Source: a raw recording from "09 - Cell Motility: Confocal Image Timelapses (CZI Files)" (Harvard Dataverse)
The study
Live cells with a constitutive red reporter were imaged hourly in hydrogels (3D culture inferred) under three conditions: Control, Stiff and CondMed (inferred: untreated, gel stiffening, conditioned medium). Each has three gels and three fields per gel, in four sessions. Species, cell type and gel composition are not stated.

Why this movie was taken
It is one recording of many, made for cell tracking; this is Control, gel 3, field 1, first session. Both panels show one 639 µm field (10x/0.30, 1.07 µm/pixel). Left, grey: red reporter, maximum projection of 27 planes, nominal step 5.67 µm. Right: the same signal in red over brightfield (middle plane only), which the authors used to track gel drift. There are 11 frames, 1 h apart, labelled hours 2-12; what hour 0 marks is unknown. Depth is lost in the projection. Drift is uncorrected, so motion shared by the whole field is gel or stage drift. Cells can brighten or fade by entering or leaving the imaged depth, and the brightest parts saturate. Brightfield also shows objects outside that depth, so lack of red does not mean lack of reporter. Large round brightfield outlines are unidentified.

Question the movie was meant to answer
Do cells in a control hydrogel move or change shape over these 10 h, and how much, once shared drift is discounted?

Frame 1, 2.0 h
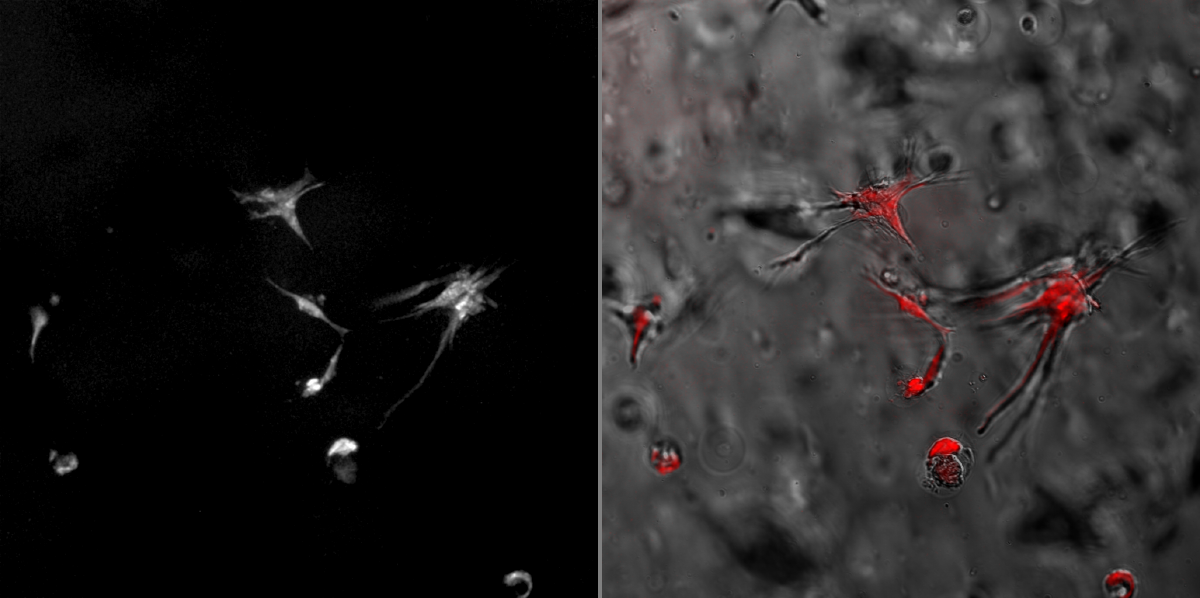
The cells here live embedded in a hydrogel and carry a constitutive red reporter that fills them and reveals their shape, though not any particular pathway. In other 3D gels, mesenchymal cells extend actin-driven protrusions, grip the matrix through integrins and pull with actomyosin. To advance their bodies they must also squeeze through, deform or degrade the mesh. This control recording asks how much of that activity becomes real displacement or reshaping once shared drift is removed.

At 2 h the population is already mixed. The uppermost cell is stellate, with several tapering arms, and the large cell to its right sends out a bundle of processes, one roughly 140 µm long, so the gel evidently permits extensive spreading. That bundle could belong to more than one overlapping cell. Between them, two slender cells appear to meet tip to tip, although the projection cannot prove contact. Brightfield shows processes reaching past the reporter signal, so arms may be longer than the fluorescence suggests.

Other cells are compact: the one below the slender pair has a bright cap over a dim, granular body, and another at the lower edge forms a crescent. They may be unspread, dying or several cells clustered together; one frame cannot distinguish these, nor show who is migrating.

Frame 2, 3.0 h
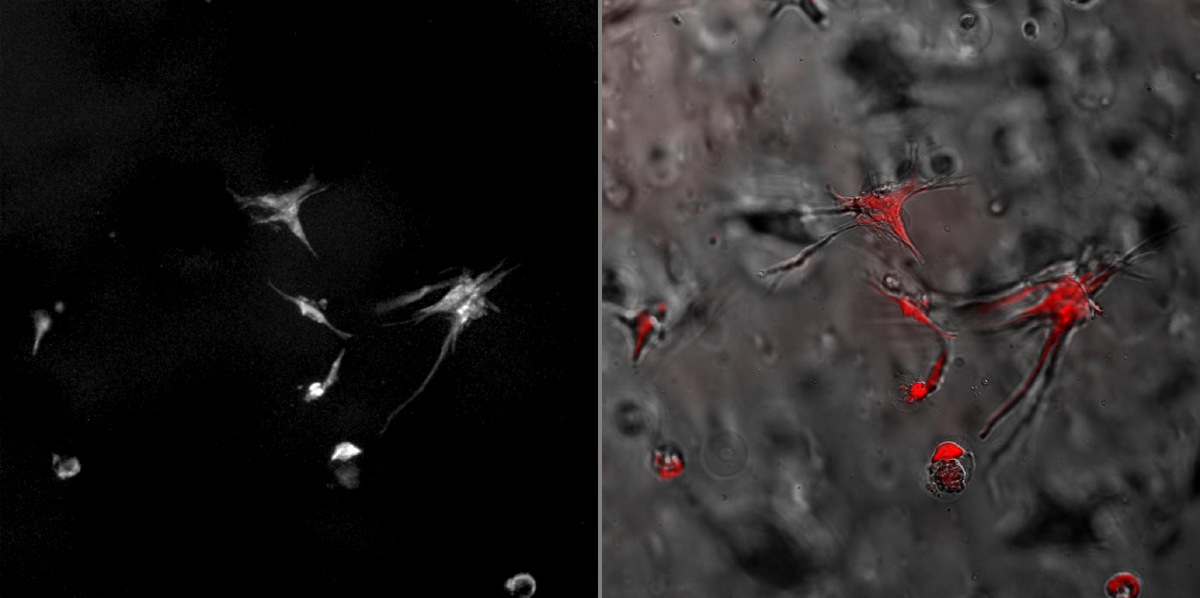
The cells mostly hold their ground this hour, remodelling their edges rather than moving their bodies. The compact cells, the large cell and an unidentified round outline in the gel all shift together by about 5-6 µm, so that displacement is drift. Relative to them, no cell body clearly relocates. The large cell's longest process keeps its length and gentle bend, which suggests a stable, probably anchored arm.

The stellate cell is more active: its left arm now ends in a thin extension roughly 15 µm farther out, consistent with actin-driven probing of the gel, although a tip rising into the imaged depth would look similar. In the slender pair, the upper cell's forked end narrows to a single point and the gap to its neighbour widens slightly. Any contact was therefore slight or only apparent in projection.

The compact cell's bright cap becomes more angular while its dim granular body stays put. That reshaping suggests the cap is a live cell, perhaps separate from the granular body.

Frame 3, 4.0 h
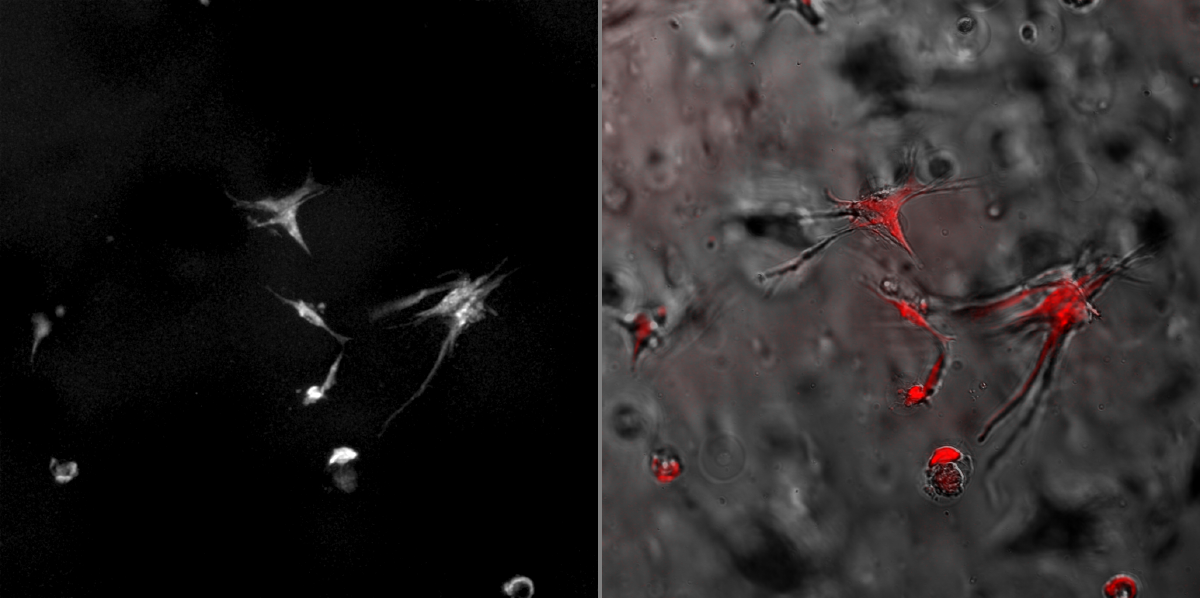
The cells hold their positions for a second hour, keeping their arms in place while only fine edges change. The compact cells, the round outline and nearby gel features again shift together by about 4-5 µm. The stellate cell's lower tip and long lower-left arm move with them in brightfield, so the cell has not migrated. A stationary body with steady arms probably reflects balanced adhesion and pull, or a mesh that resists passage of the body; this movie measures neither.

The stellate cell's thin left extension persists, favouring a held protrusion over brief flicker. In brightfield, its right-hand arm can be traced perhaps 10-15 µm farther, either slow outgrowth or a tip coming into focus.

The lower slender cell now shows a short stub beside its bright end, in reporter and brightfield alike, possibly the start of a new protrusion. The pair's facing ends again appear nearly joined in projection, and the upper cell's end is forked again. The separation noted at 3 h was therefore not lasting, and contact remains unproven. The compact cell's cap becomes more rounded again, so its angular shape was transient and is weaker evidence of a live cell than I suggested.

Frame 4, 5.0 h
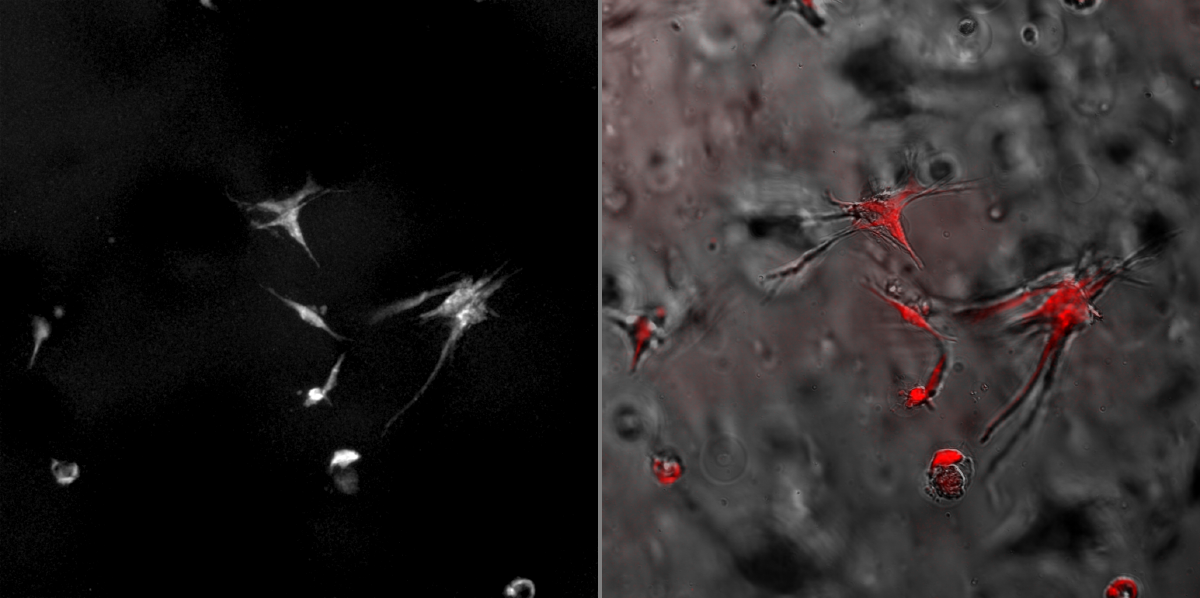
The cells still keep their bodies in place while selected edges change. The round outline and compact cells share a drift of about 2.5-3 µm, and the stellate and large cell bodies move with it. Reporter reaches roughly 10 µm farther down the stellate cell's lower arm, but in brightfield that arm's tip stays where it was at 4 h. The cell is therefore probably filling an arm it already had, or that arm is becoming easier to detect, rather than growing a new length. Its right arm shows reporter almost 20 µm farther out, also along an arm brightfield already showed at 4 h.

In the slender pair, the upper cell draws in the branch that faced its neighbour and becomes more spindle-shaped, its far end regaining perhaps 10 µm of reporter while the gap reopens. The branch is lost in brightfield too, which favours real remodelling of the tip and shows no lasting junction. The lower cell's stub lengthens by about 5 µm into a short spur, strengthening the case for a new protrusion. The large cell's long process holds, consistent with stable anchorage.

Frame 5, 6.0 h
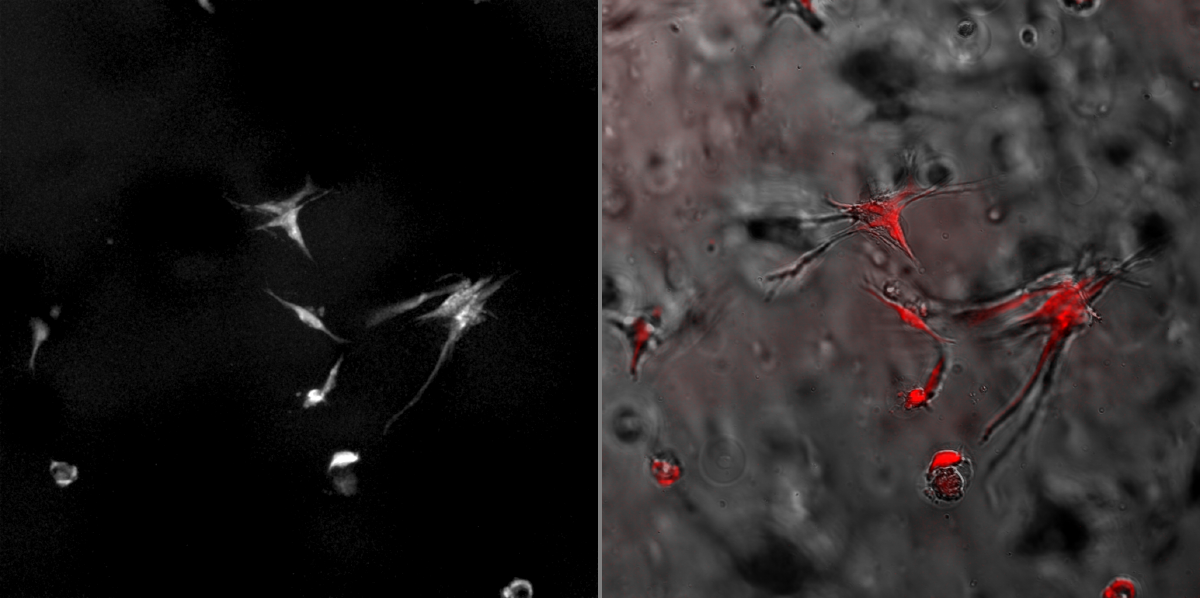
The cells keep their bodies anchored, and the gel is settling: the compact cells and gel features share only about 2 µm of drift, and no cell body clearly moves beyond it. With less shared motion, the stillness noted earlier is more convincing.

Reporter in the stellate cell's lower arm ends roughly 10 µm farther back, while brightfield still traces the arm to the same tip. Thinning or emptying of the arm's end, or a tip leaving the imaged depth, fits better than retraction of the whole arm. Its right arm likewise loses reporter but not its brightfield outline. Reporter has also thinned steadily on the left side of this cell's body since 3 h, where the arms themselves remain, so its contents may be shifting within a fixed outline.

The compact cell's cap is angular again and sends a short point outward, while its granular partner stays put. This recurring reshaping favours a live, contractile cap, though it does not prove it. The large cell's long process persists. The lower slender cell's spur also persists but is a few micrometres shorter, so its extension is not steady.

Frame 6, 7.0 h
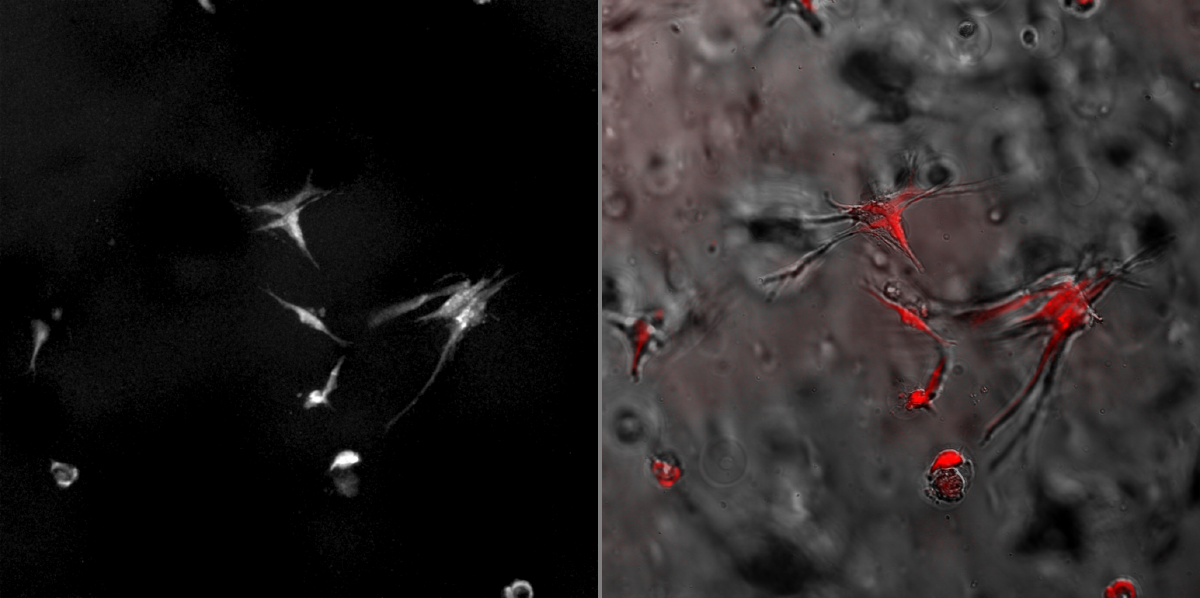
The cells stay anchored for another hour while they redistribute their edges and contents. The compact cells show only about 1-2 µm of drift, and no cell outline clearly moves beyond it.

The clearest edge change is in the lower slender cell: its bright end becomes dimmer and more ragged, and the spur beside it re-extends by about 5 µm past its 6 h length. Its return along the same course since 5 h favours a real actin-driven protrusion, yet the cell's opposite tip stays put, so it is probing without translocating.

The stellate cell is shifting its reporter-filled mass. Reporter fades from the end of the left extension, by about 10 µm, and thins across the left side of the body, while the lower body gets slightly brighter; the centre of its reporter now lies about 5-6 µm away from the left arms relative to 2 h. Brightfield still shows the left extension at full length with a rounded tip, so this is cytoplasm leaving or thinning over held arms rather than retraction, although a slow tilt or change in depth could look similar.

The large cell's long process keeps its tip position, while brightfield traces its upper-right arms a little farther out, by outgrowth or improved focus. The compact cell's cap keeps its point.

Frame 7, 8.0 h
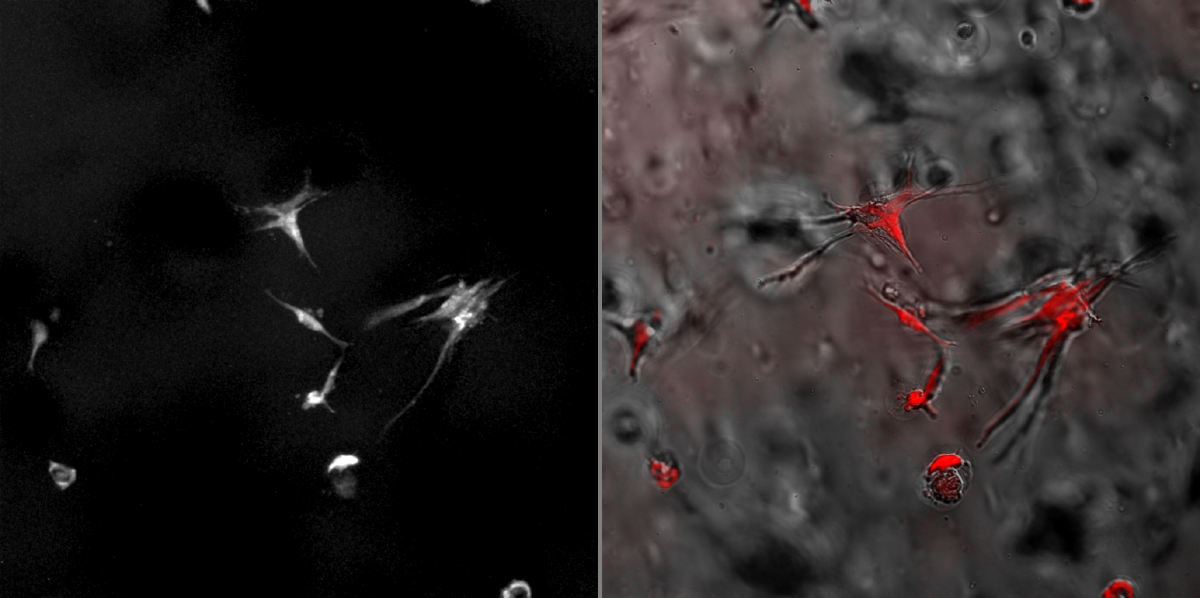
The cells stay anchored while a few edges keep remodelling. The compact cell's granular body and nearby gel features share about 2 µm of drift, and no cell outline clearly moves beyond it.

The lower slender cell's spur is the most consistent sign of directed activity: brightfield shows it about 5 µm longer beyond drift, its second successive hourly gain and its greatest length so far. That favours slow actin-driven outgrowth, yet the cell's bright end has not followed, so whatever grip the spur has is not pulling the body along. The upper slender cell re-forms its branch toward this neighbour, visible in brightfield as well, and the neighbour's arm fills a little farther, so the gap nearly closes again. Tip remodelling is therefore real; a junction is not shown.

The compact cell's cap flattens against its immobile partner and keeps its short point, adding modest support for a live, deformable cap. In the stellate cell the reporter-filled mass moves about another micrometre away from the left arms, whose outlines persist, and its right arm loses some reporter. The large cell's long process holds, but a second, parallel arm beside it is traceable about 10 µm less far in brightfield, through partial withdrawal or a loss of focus.

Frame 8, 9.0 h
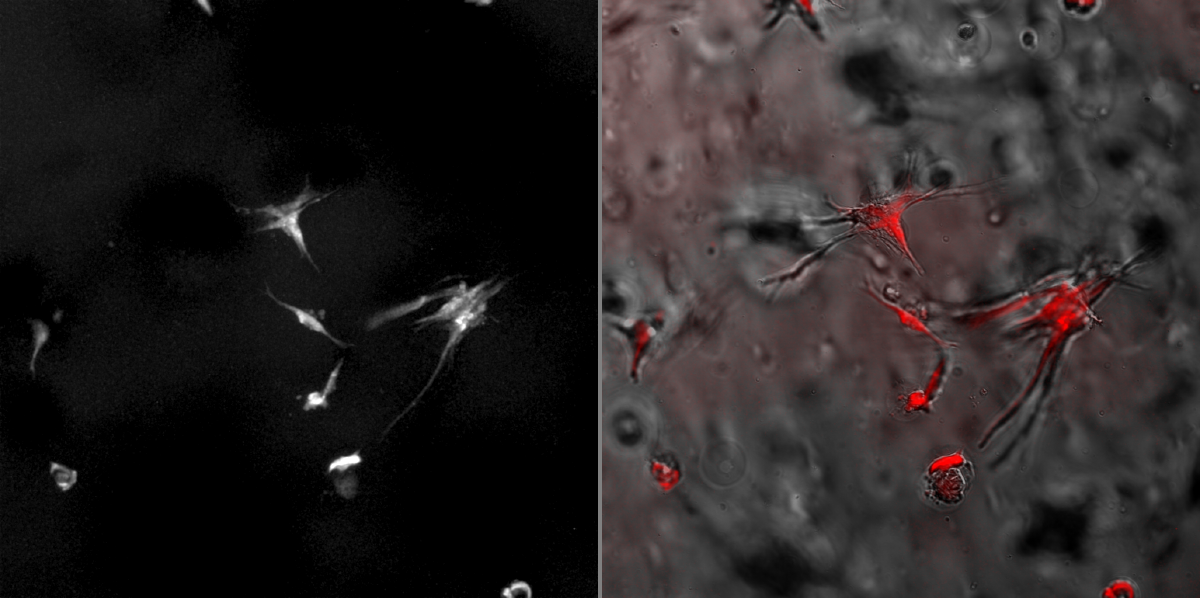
The cells remain anchored and keep trading small protrusions without net travel: nearby gel features share only about 1-2 µm of drift, and no cell outline clearly moves beyond it.

The lower slender cell pulls back its spur this hour. Reporter and brightfield both lose about 10 µm of it, leaving only a blunt foot at its base, so this is true retraction rather than a change in detection. The slow outgrowth favoured at 8 h was therefore not sustained: the spur probably failed to form an adhesion strong enough to hold, or was withdrawn by contraction, and the cell gained no ground from it. The upper slender cell also withdraws the branch facing its neighbour, and reporter draws slightly back in the lower cell's upper arm, reopening the gap and again arguing against a lasting junction.

The compact cell's cap becomes bar-like over its unmoved partner, continuing its reshaping. The stellate cell's long lower-left arm and its short side branch hold, as they have since 2 h, which suggests firmly anchored arms despite the earlier loss of reporter from that side of the body. The large cell's long process also holds, while its upper-right arms are traceable less far, making their earlier gain doubtful as lasting growth.

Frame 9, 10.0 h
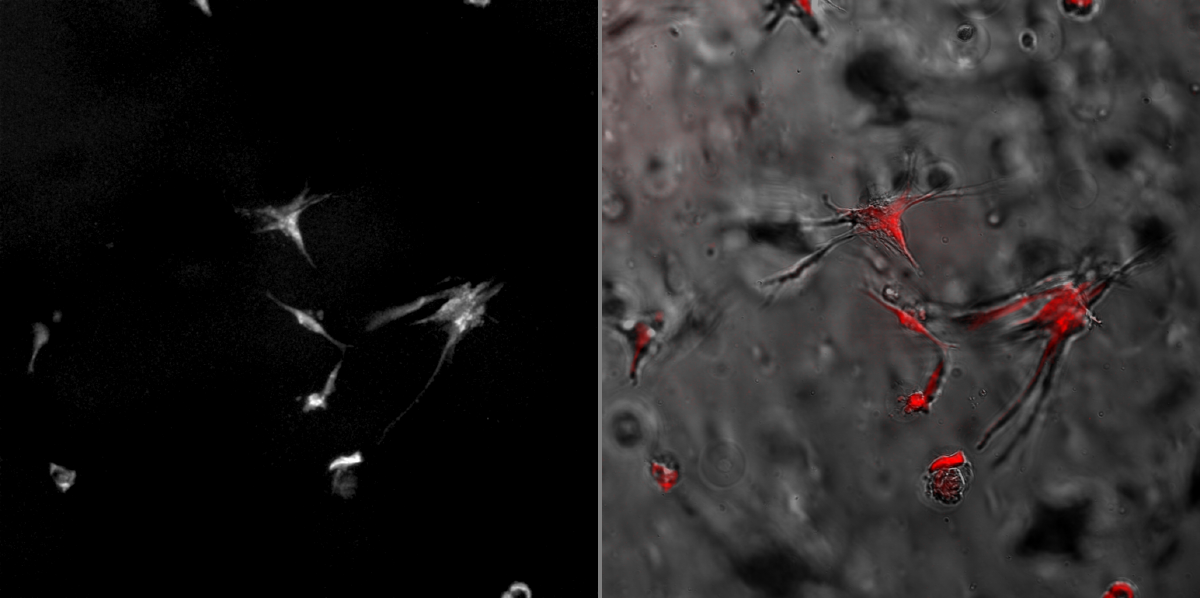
The compact cell produces the most notable change so far: a faint reporter-filled strand now runs from the underside of its cap along one side of the granular partner for roughly 15-20 µm. Nothing comparable lay there in earlier hours, and it appears although the imaging is dimmer. The cap is probably a live cell sending a process around its neighbour, perhaps one that is dying; flow of material within a single damaged cell could look similar. The cap itself stays bar-like, and the partner's outline does not move.

Elsewhere the cells remain anchored, with only about 1-2 µm of shared drift. The upper slender cell's near tip forks again, in brightfield too, sending a short branch toward its lower neighbour and narrowing the gap. This end has forked and simplified before, so it fits repeated probing better than a lasting junction.

The stellate cell's visible reporter ends several micrometres farther back in several arms, and the far arm of the upper slender cell shortens similarly. Diffuse background dims sharply this hour, as it does in other control gels, so poorer detection explains much of this; brightfield still shows the stellate cell's main arms. The large cell's long process keeps its tip, but a side process from its upper-right arm is traceable about 15-20 µm less far in brightfield, by withdrawal or loss of focus.

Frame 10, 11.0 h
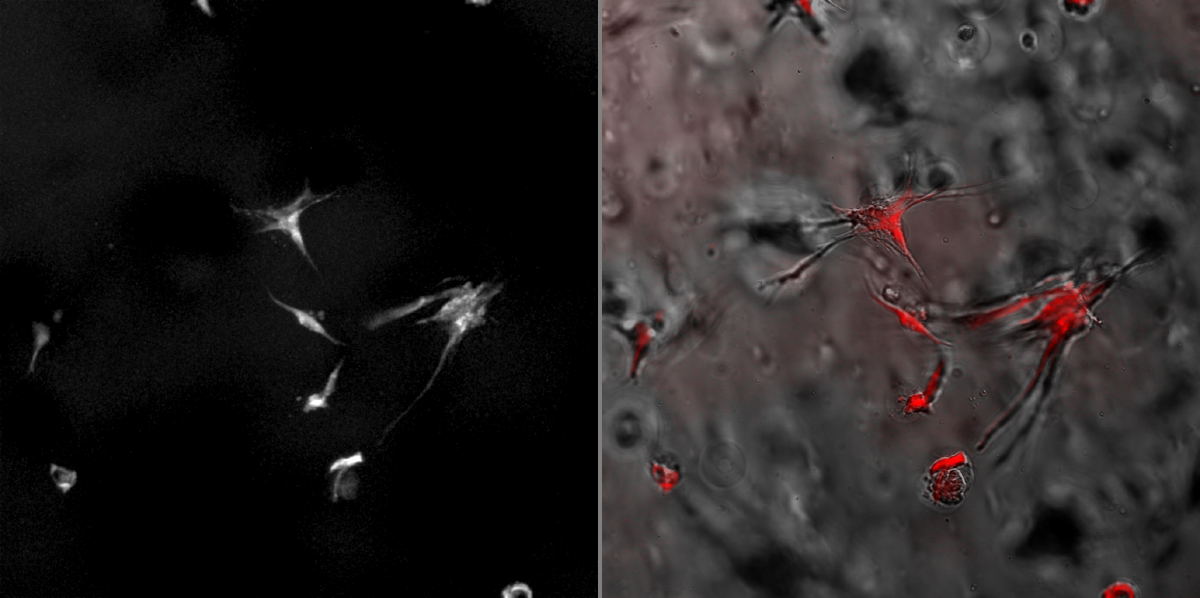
The compact cell's cap extends its new process: the strand beside the granular partner brightens and now runs about 35-40 µm, ending in a small foot near the partner's far edge. Doubling in length in an hour while keeping one course, it behaves like an active protrusion. A live cap reaching around a dying neighbour is the likeliest reading; in culture, fibroblasts can engulf dying cells of their own kind (PMC6796833), but engulfment is not shown here. The cap stays angular and bar-like.

The other cells remain anchored, with less than about 1-2 µm of shared drift. The stellate cell's lower arm grows: its reporter reaches roughly 10-15 µm farther and brightfield shows the tip about 10 µm beyond where it had stood since 2 h, so this is probably real actin-driven extension. Meanwhile its thin left extension loses its hooked, rounded end in brightfield, suggesting withdrawal on the side already depleted of reporter. The brighter imaging restores some signal elsewhere, including the upper slender cell's far arm, supporting poorer detection at 10 h.

In the slender pair, the upper cell withdraws the branch facing its neighbour, while the lower cell's upper arm stays at about the same reach. The gap of roughly 10 µm therefore reopens through the upper tip alone, again arguing against a lasting junction. The large cell's upper-right side process is almost gone in brightfield.

